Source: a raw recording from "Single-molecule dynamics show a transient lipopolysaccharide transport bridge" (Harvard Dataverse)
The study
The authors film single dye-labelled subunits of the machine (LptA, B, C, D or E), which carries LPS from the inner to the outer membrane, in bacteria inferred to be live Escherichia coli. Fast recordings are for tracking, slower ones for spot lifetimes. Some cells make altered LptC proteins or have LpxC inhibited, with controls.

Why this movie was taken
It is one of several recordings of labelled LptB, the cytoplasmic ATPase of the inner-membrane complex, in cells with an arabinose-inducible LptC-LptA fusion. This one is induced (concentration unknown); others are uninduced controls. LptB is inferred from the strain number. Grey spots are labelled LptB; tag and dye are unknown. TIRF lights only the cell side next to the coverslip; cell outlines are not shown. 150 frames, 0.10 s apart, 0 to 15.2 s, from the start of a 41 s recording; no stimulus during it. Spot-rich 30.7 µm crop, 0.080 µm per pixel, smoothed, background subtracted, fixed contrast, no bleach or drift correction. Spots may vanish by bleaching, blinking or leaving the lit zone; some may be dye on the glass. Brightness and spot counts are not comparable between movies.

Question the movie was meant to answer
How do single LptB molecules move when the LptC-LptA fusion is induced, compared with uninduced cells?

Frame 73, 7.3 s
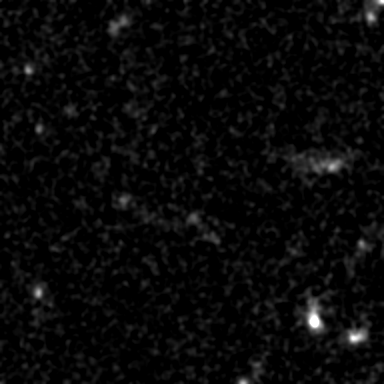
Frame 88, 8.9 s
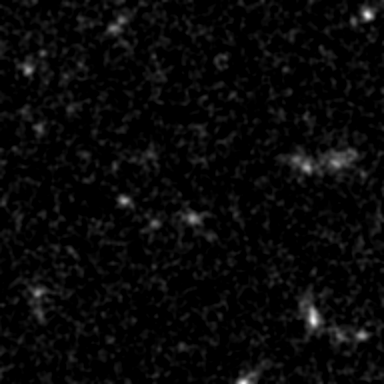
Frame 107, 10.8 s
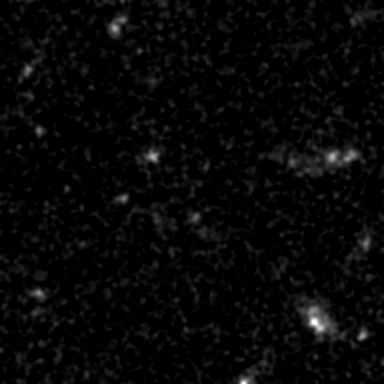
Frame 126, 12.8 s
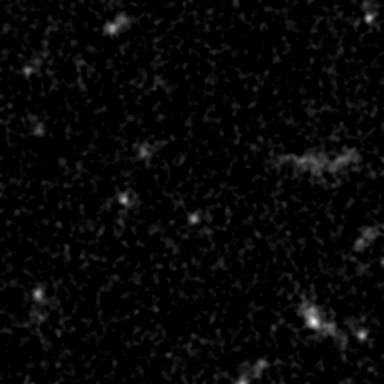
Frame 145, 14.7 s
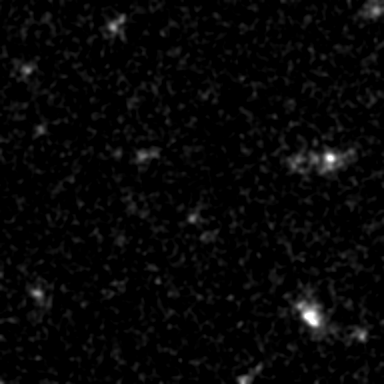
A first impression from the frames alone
One small site appears to hold LptB three times, with dark or displaced intervals between. Frames: compact LptB replaces haze at about 7.0-7.3 s and stays, shifting by about 0.4 µm, until about 9.8-10.2 s. It returns at about 11.8 s and stays to about 14.3 s, then signal moves off toward the field edge. At 15.2 s a compact peak lies again within an estimated 0.2 µm of the 7.3 s and 12-13 s positions. Note 20 called this last peak another molecule but did not link it to the old site. Established: LptB binds LptFG, so an anchored LptFG should be able to accept LptB more than once. Inference: while the second molecule moves away, the reappearance at 15.2 s looks more like reoccupation than one dye blinking. The first return could still be blinking.

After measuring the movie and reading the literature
One spot darkened and returned; third visit fails
At one place in one bacterium a glowing transport-ATPase spot went dark for 1.6 seconds and came back about 50 nm from where it first sat, once and not twice as claimed, and nothing here shows whether it was the same molecule or a new one.

LptB is the ATPase that docks on LptFG to power LPS extraction. An anchored LptFG seen taking up LptB repeatedly would show exchange. The first reader proposed three occupancies of one site; I find two stays with matching positions, at one site in one cell.

The third visit fails. Its peaks lie 5.0 and then 2.8 px from the first position in two successive frames, while no frame of the matched stays strays beyond 1.99 px, and there is little light at the site itself. It does coexist with an emitter at the crop corner, so two emitters are present, but elsewhere.

The first return is real. A spot sits still from 7.2 to 8.4 s, lies on average 0.30 µm away until 10.0 s, vanishes in one frame, and reappears at 11.7 s, 52 nm from where it began (95% 0.16-1.37 px). Because the peak had already shifted, the darkness does not look like the emptying of a fixed site. This is not clean: light near the first position persists in 6 of 16 frames.

Cell light returned to baseline for the first second of darkness, so the dye was off, out of the lit zone or outside the crop; in the last half second it was somewhat higher, so a mobile molecule may have been present. The returning spot is about 20% brighter, which favours neither reading strongly.

Comparison with five other movies cuts both ways. Near returns after verified darkness are rare: three, including this one, among 130 ended site-stays, although the detector recovers every injected return up to 3 px. One is a clear blink-like event in an uninduced movie; another is doubtful because its cell is crowded. So such returns do not need the fusion, but long blinks are uncommon and I cannot call blinking proven. Return distances show no excess at short range.

The excerpt matters. The crop cuts this cell, only the first 150 of 400 frames are supplied, TIRF hides motion away from the glass, and 0.1 s exposures blur fast motion into haze. A disappearance could therefore be produced by excerpting or projection. Smoothing and enlargement correlate neighbouring pixels, but static spots give 0.5-0.7 px scatter under the same processing.

I put about 50% on one molecule that became temporarily invisible, 15% on one molecule revisiting a fixed site, 10% on two molecules at a fixed site, 15% on chance and 10% on mixtures. These are judgements. The source paper was unreadable. SecA is already reported to revisit membrane spots under CCCP. Still needed: the uncropped remainder, fixed-cell blinking and labelled LptF.

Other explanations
1. Fixed site holding the same molecule twice (about 15%). For: A and stay 2 agree within 95% 0.16-1.37 px. Against: wandering to B first; no site marker.
2. Fixed site, two successive LptB molecules, the reader's idea (about 10%). For: haze rises for 0.3 s before stay 1 and 0.5 s before stay 2; second stay 20% brighter; some light remains near A during B (6 of 16 frames). Against: third visit fails; no identity evidence; LptFG not imaged.
3. Independent molecule pausing nearby by chance (about 15%). For: ring counts fit area. Against: 0.65 px agreement has under 1% chance per pair over the 483-px visible cell, though more if motion is confined or after choosing among many stays.
4. Cell rocking, overlapping emitters or a mixture (about 10%). Haze centroid moved about 1.3 px from A to B, contaminated by the spot, so rocking is not excluded. Stage drift of 3.8 px is excluded: four reference spots moved at most about 1.1 px, without common direction.
5. Repeated frames: none.

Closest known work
Nearest opened: PMC7809386 (passages read). SecA, a membrane-transport ATPase in live E. coli, switches between cytosolic, membrane-diffusing and temporarily immobile states, and under CCCP repeatedly and transiently localises to the same membrane spots. Same: single-molecule view of a transport ATPase pausing and revisiting spots. Differs: other protein; revisits seen under CCCP. Left as new: one unproven LptB return, n=1.

PMC12075633 (passages read): smFRET of ECF-CbrT; a membrane S-component leaves and rejoins its ATPase module in liposomes. Same: transporter subunit exchange. Differs: other subunit, in vitro, direct interaction readout.

PMC4161238 (abstract only): FliN turnover in the flagellar motor. PMC8727689 (abstract only): Lpt complex stability after component degradation. PMC10842706: source paper, not opened.

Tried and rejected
- A loose stay linker gave many near returns in all movies. I judged that faint spots dipping below threshold could explain them and replaced it by the verified-dark rule; this lowers the blinking count.
- My earlier 5-px ring test: injections show recovery 192/192 at 0-3 px, 153/192 at 4 px, 0/192 at 5 px, so the outermost ring is unreliable and dropped.
- My earlier claim that A was empty during B: softened, since A amplitude stays above dark level.
- My earlier bound of 0.6 px on static-spot shift: corrected to about 1.1 px.
- Two-emitter fits did not improve stay B (rms 12.1 vs 9.8) but did f139-140 (9.6 vs 14.2); the two-emitter fit had fixed width, so it is not decisive.
- The haze-centroid rocking test is inconclusive.

